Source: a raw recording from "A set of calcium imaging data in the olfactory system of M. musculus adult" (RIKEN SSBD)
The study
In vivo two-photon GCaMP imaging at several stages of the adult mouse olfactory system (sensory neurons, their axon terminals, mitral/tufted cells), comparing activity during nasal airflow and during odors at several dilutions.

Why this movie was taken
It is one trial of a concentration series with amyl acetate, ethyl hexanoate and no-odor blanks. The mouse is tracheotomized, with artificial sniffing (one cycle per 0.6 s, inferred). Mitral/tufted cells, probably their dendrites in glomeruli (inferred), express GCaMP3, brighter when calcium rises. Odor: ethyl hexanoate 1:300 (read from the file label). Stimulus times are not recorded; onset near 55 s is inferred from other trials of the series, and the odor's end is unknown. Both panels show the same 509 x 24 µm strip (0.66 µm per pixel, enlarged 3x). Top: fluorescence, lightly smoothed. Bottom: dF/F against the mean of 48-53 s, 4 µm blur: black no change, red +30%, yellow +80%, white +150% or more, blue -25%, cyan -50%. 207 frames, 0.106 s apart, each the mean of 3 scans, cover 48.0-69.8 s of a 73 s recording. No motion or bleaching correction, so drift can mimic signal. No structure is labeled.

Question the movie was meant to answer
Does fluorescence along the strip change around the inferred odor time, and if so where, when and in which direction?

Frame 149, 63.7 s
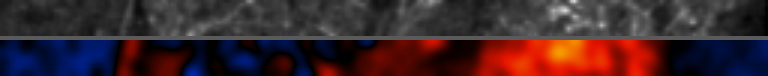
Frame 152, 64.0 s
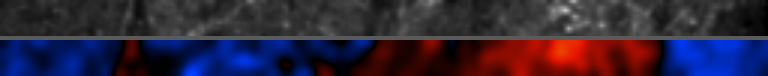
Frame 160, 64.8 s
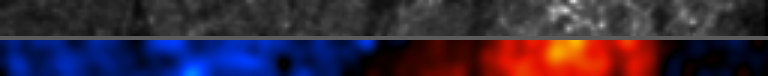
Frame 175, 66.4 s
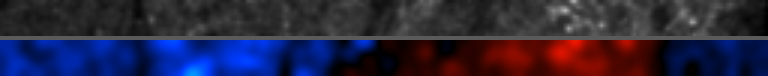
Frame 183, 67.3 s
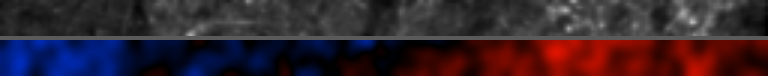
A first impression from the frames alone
After the odor, two adjacent channels lose both their level and their airflow rhythm while other tissue in the same strip keeps cycling. Seen: from about 64.0 s both channels sink to roughly 10-15% below baseline and their sniff swing falls to about 1% or less, while the clumped tissue still cycles every 0.6 s. The curved-process territory strongly followed airflow before the odor and was not strongly excited by it, so the silence is not simply the after-effect of a large local calcium load. Loss of rhythm argues against bleaching or a constant offset. Inference: airflow-driven sensory release, or the output neurons' response to it, is gated off for several sniffs, either by presynaptic inhibition or by adaptation of receptors shared by odor and airflow. Odor-evoked suppression of output neurons is known; a post-odor, channel-restricted loss of airflow drive is the part worth a second look. New puncta become visible in this territory during the low, so local defocus is a real rival.

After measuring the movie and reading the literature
After odor, two patches stop following airflow
In one of two trials with a fruity odor, in one mouse, two neighboring patches of smell-relay tissue dimmed by about a quarter and stopped pulsing with each artificial sniff a second or two after the presumed end of the odor, while tissue elsewhere in the same strip kept pulsing; the cause is untested.

The tests that would locate the cause cannot be run on these files: no sensory-terminal or glutamate signal, drug, reference dye, z-stack, valve record or repeat. The full event is present in 1 of 2 ethyl hexanoate trials and 0 of 3 others, in one mouse.

What is seen: before odor, the left glomerulus, the curved-process territory and the outer tissue brighten and dim with each artificial sniff. Ethyl hexanoate 1:300 strongly excites the left glomerulus; the territory is barely raised, but its remaining rhythm moves by 108-154 degrees. A second or two after the inferred odor end, following a brief territory burst of +33%, both patches fade. From 64 to 67 s sniff amplitude is 0.4% in the left glomerulus instead of 6.9%, and 1-2% in the territory instead of 8-12%; means are 16-32% below baseline, deeper than first reported. Outer tissue still cycles at 16% and clumps at 12%. Injected rhythms are recovered, and frame averaging costs only 5%, so processing did not create the silence. Neighboring texture does not shift, and the territory's own texture returns, so defocus is unlikely, though not excluded.

The territory restarts over a few sniffs, within 2 degrees of its original phase. Its large late amplitude is not specific, since amyl acetate trials also end high.

Repeats: at 1:100 part of the territory nearly loses rhythm, but the mean falls only 8%, the left glomerulus stays bright, the airflow phase does not return, and cancellation of shifted rhythms could explain it. The odor phase shift itself repeats, in 2 of 2 ethyl hexanoate and 0 of 2 amyl acetate trials. Partial rhythm loss also occurs in outer tissue in three odor trials.

What is inferred: activity in these patches paused and calcium ran down. Loss of sniff drive alone can explain the territory's depth only with slow decay, and does not explain the left glomerulus; my earlier stronger claim is withdrawn. Sensory adaptation or reduced release, the patch's own after-effect, and bulb inhibition remain open. The burst weakens the reader's argument against local load. Clump-driven inhibition is disfavored by both amyl acetate trials.

Nearest known, opened: PMC13066794, post-odor suppression in mitral/tufted glomeruli, and PMC8059884, suppression through reduced glutamate. Left as new is a channel-specific loss of odorless-airflow rhythm with phase-preserving restart, from one trial. The likely source paper was unavailable.

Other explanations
1. Local defocus or motion, 4%. For: puncta appear and territory texture drops to 0.82. Against: no shift, flanking texture kept, texture 0.96 on recovery, phase returns within 2 deg. Puncta are probably non-rhythmic processes left visible when sniff-driven ones dim (inferred; column 285 falls 11%). A z-stack is needed to exclude it.

2. Bleaching, offset, airflow failure or processing, 2%. Three-scan averaging lowers a 1.67 Hz rhythm by only 5%, gamma changes depth but not sign, and all regions share the same processing.

3. Cancellation of two rhythms of opposed phase, 4% at 1:300 because the mean falls by a quarter with it. At 1:100 it is a serious rival: phase is shifted, mean falls only 8%, and the left glomerulus reaches 0.6% amplitude while its mean is still raised.

4. After-effect of the patch's own activity, 20%. For: the +33% burst at 62.8 s directly precedes the fall, against the reader's claim that local load is not the cause. Against: a larger burst at 1:100 (+55% or more) preceded a shallower low, though residual odor could mask it.

5. Other bulb inhibition, 15%, of which clump-driven lateral inhibition about 5%. For: clumps are +54% in the silent window. Against: in 2 of 2 amyl acetate trials clumps reach +100% or more while the territory rises and keeps its rhythm.

6. GABA-B presynaptic gating versus receptor adaptation: both within the 45% sensory share; not separable here.

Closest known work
NEAREST: PMC13066794 (opened passages): mitral/tufted glomerular dendrites in awake mice show odor OFF responses anticorrelated with ON responses, lasting seconds, including suppression after offset. Same: post-odor suppression in the same compartment. Differs: GCaMP6f, no airflow rhythm followed in the passages read. Left as new: the sniff-by-sniff view that airflow rhythm is lost with the level, then restarts at its original phase (1 trial).

PMC8059884 (opened passages): mitral/tufted calcium suppression nearly always accompanied by reduced glutamate, possibly from sensory adaptation, receptor-level inhibition or loss of external-tufted drive. Same mechanism class. Differs: suppression scored only to 0.5 s after offset; no airflow blackout described in those passages.

PMC4585128 (opened passages): 30 s of odor reduces later odor responses for minutes, attributed to peripheral adaptation. Differs: tests odor, not odorless airflow.

PMC13116878 (opened passages): airflow-evoked sensory spiking helps set basal glomerular activity. Differs: slow maps.

PMC7335155 (opened passages): antagonism and inhibitory responses in sensory neurons. Differs: mixtures, during odor.

PMC8474650 (opened, few passages): bulb contribution to adaptation to repeated odor.

PMC11908152 (opened passages): concentration-dependent suppression of mitral/tufted glomeruli.

PMC4463813 (not opened; abstract only): mitral-cell afterhyperpolarization; a lead for rival 4.

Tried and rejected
Defocus or shift: not supported by texture and registration. Global loss of sniffing: rejected by outer tissue and clumps. Blind amplitude measure: injected rhythms recovered. Gamma: -25% linear, -20% displayed. Averaging: 5% attenuation. Random loss without odor: not in the one blank. Clump-driven lateral inhibition: disfavored by 2 of 2 amyl acetate trials.

Withdrawn after re-testing: "passive decay predicts the floor, no further suppression needed" (a check fitted tau and floor together; a check shows strong dependence on tau, and too shallow a prediction for the left glomerulus).

Not specific: the large late amplitude after the silence (10.5% to 16.6%) is not proof of rebound, as territory amplitude also ends above baseline in both amyl acetate trials (13.8% to 17.2% and 13.9% to 14.5%, peaking near 19% and 16%). Partial loss of airflow rhythm is not unique to these patches: outer tissue falls from about 16-17% to about 7-8% in Ehx 1:100 and both amyl acetate trials.

Caution: baseline brightness in most regions is about a third lower in the Ehx trials than in the blank, and the 1:100 field is shifted by about 15 px, so depths should not be compared closely.

